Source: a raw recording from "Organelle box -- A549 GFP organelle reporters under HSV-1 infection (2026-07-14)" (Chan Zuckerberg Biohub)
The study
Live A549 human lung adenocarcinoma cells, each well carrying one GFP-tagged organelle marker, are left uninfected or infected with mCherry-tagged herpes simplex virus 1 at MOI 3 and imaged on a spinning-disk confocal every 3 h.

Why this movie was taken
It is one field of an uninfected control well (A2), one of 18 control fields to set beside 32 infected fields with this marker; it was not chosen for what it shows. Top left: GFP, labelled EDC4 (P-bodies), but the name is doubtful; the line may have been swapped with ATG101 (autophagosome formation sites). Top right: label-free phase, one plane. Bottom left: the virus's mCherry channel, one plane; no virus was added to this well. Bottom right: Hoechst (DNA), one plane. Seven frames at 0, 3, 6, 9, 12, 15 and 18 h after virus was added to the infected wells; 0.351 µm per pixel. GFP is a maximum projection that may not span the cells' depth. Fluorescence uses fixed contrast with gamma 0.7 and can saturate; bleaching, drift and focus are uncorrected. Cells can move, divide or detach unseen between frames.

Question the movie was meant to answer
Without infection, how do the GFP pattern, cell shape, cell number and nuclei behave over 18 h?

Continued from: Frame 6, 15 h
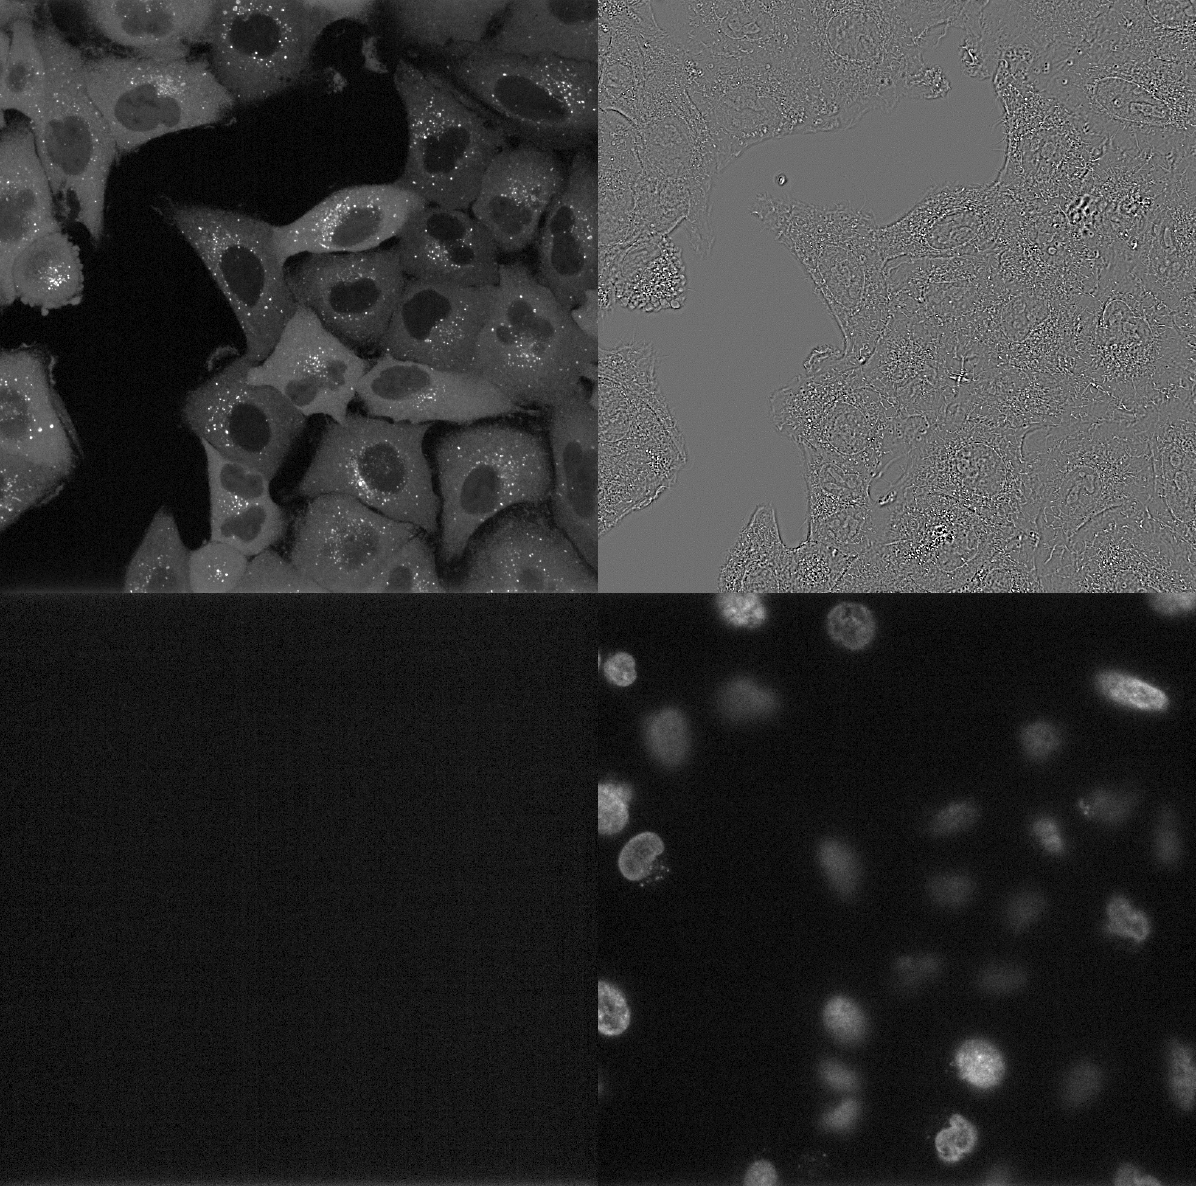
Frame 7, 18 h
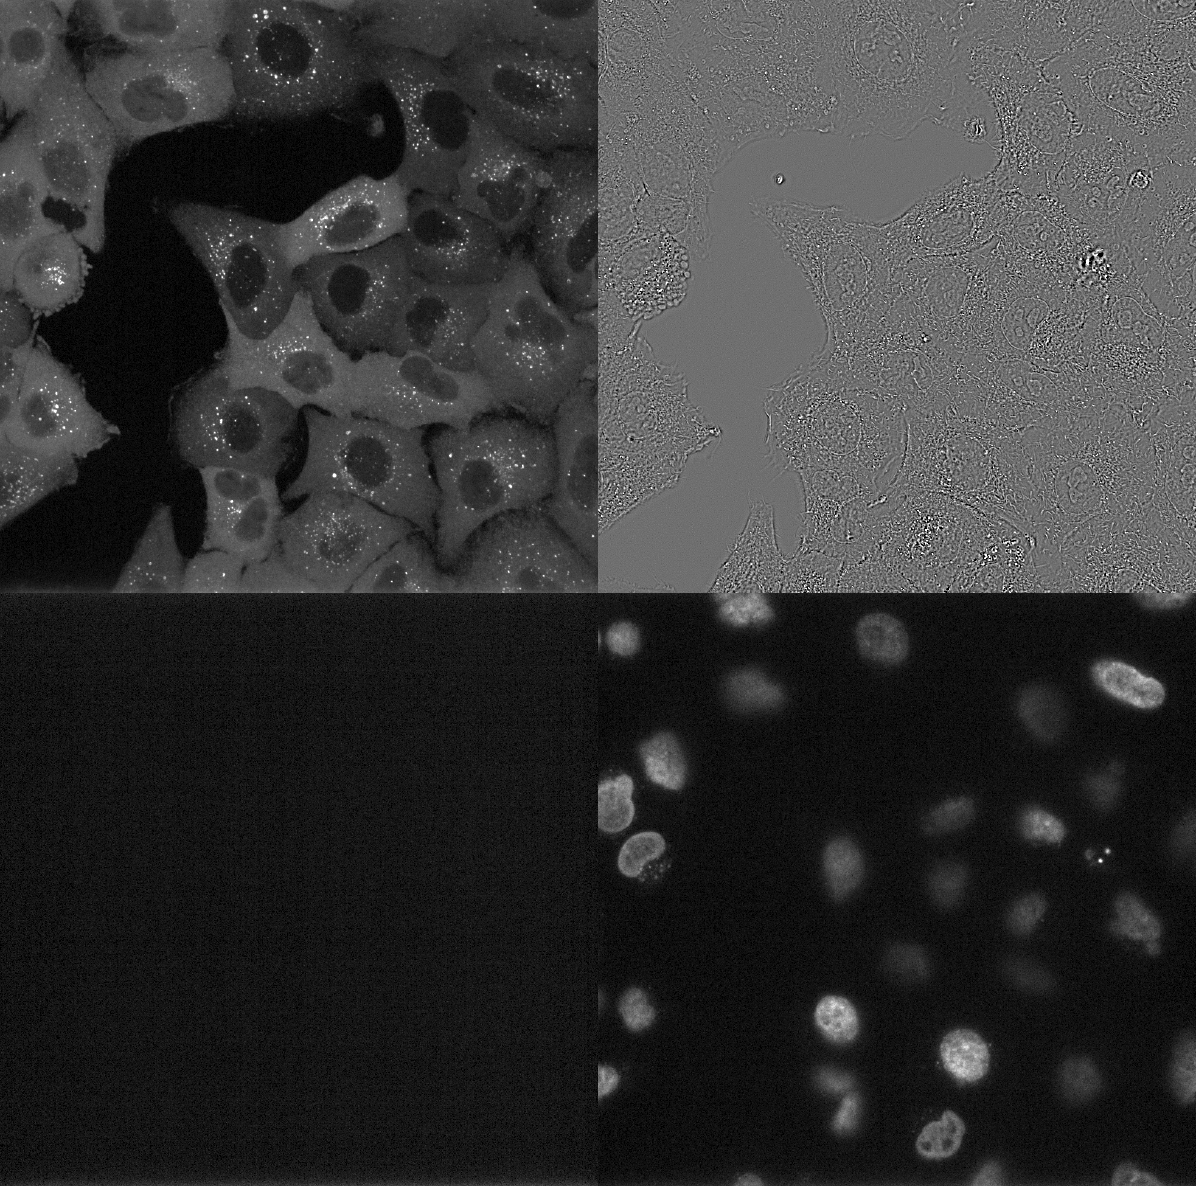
Motility and spreading dominate this interval, with no mitotic figure visible, and cells now cover about four-fifths of the field. The upper cell has flattened, its nucleus broadening, and extended across bare substrate to meet the sheet, closing the gap between them. On the opposite side, a large nucleus has been replaced by a smaller one in a newly pointed, ruffled cell, so that cell may have divided, although migration from beyond the field could look the same.

The two nuclei from the 12 h metaphase cell have drawn together until they nearly touch, still with no GFP boundary between them and with their puncta clustered beside both. Persistence of the shared cytoplasm strengthens the reading of failed cytokinesis and one binucleate cell, although a membrane marker would be needed to prove it. The rounded body beside it has flattened against the substrate, so it was not dying outright, and still shows no nucleus within view. The lobed mid-sheet nucleus has become a single oval.

Compact apoptotic DNA and its phase-dense debris have shifted within the sheet, probably carried by neighbours, perhaps after engulfment. The knobbly cell stays rounded, its nucleus intact with specks alongside.

Interphase puncta persist, varying between cells without population-wide loss; mCherry stays empty.

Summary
Uninfected A549 cells behave as a growing, motile epithelium while keeping GFP in two pools, diffuse cytosol and bright cytoplasmic puncta. At 0 h, a sheet, stretched spindles and multinucleate or lobed-nucleus cells surround bare substrate. Cells crawled and made new contacts by 3 h. New daughter pairs appeared at 6 and 9 h, flattening into the sheet as their nuclei broadened. At 12 h one cell was in mitosis, rounded with condensed chromosomes and only faint, scattered puncta. By 15 h it had become two nuclei in apparently one cytoplasm, with bright puncta back; other divisions probably occurred unseen. Between 0 and 18 h, spreading, division and entry raised cell cover from about 53% to 81% of the field. One cell already dying at 0 h broke apart by 9 h, leaving compact DNA bodies. A knobbly, rounded cell survived throughout. The puncta are more numerous than is usual for P-bodies, and their mitotic dimming would fit EDC4 or ATG101, so the movie does not establish the marker's identity.

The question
The movie answers partly. Interphase puncta persist from 0 to 18 h, varying between cells. The brightest dimmed between 0 and 3 h without a general fall in diffuse GFP, then held roughly steady in total number (about 200 to 250). Per nucleus they fell from about 14 to 8, mostly by 3 h; two other control fields also fell, by about a third over 18 h, so such a drop needs no virus. A marked loss at 12 h was mitotic and reversed by 15 h. Most cells stay spread, and spindles broaden as they join the sheet (0, 9, 18 h). Visible nuclei rise from roughly twenty to about thirty, through division and probably entry from outside the field. Most nuclei remain intact; their changing Hoechst brightness largely follows cell cycle and focal plane. Rounding and apoptosis occur without virus, and mCherry stays empty. One field sampled every 3 h cannot give reliable division, death or puncta rates.

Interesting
1. The 12 h mitotic cell's two nuclei share a cytoplasm with no visible boundary at 15 and 18 h. Cytokinesis probably failed, perhaps one route to the multinucleate cells present at 0 h. A rounded body with puncta and DNA specks but no visible nucleus lay against it at 15 h and flattened by 18 h; it may be anucleate cytoplasm from that division or a neighbour cut by the field edge. Confidence is moderate for the binucleate cell and low for the body. Test with a membrane marker and imaging every few minutes.

2. Hoechst specks lie beside the knobbly cell's intact nucleus from 12 h, and also beside several healthy-looking nuclei from 0 h, around the 12 h mitotic chromosomes and in other control fields. They often share the juxtanuclear region with GFP puncta but do not match them one to one. They are therefore not peculiar to a failing cell; mitochondrial nucleoids, lysosomal dye or DNA, debris and mycoplasma are all possible. Test with lamin, cGAS, LAMP1 and mitochondrial stains, plus mycoplasma PCR.

3. Bright puncta fell from about nine to one at metaphase and returned within 3 h, while faint ones stayed scattered. Metaphase-like cells in two other control fields likewise had at most three bright puncta, so cell-cycle control of assembly is likely, though the stacks may miss part of a rounded cell. Because P-body structures and ULK1-ATG13 both disperse in mitosis [PMC3534667, PMC7282624], this does not identify the marker. Test with full-depth, rapid imaging and DDX6 or DCP1A co-staining; ATG13 or FIP200 would check the ATG101 alternative.

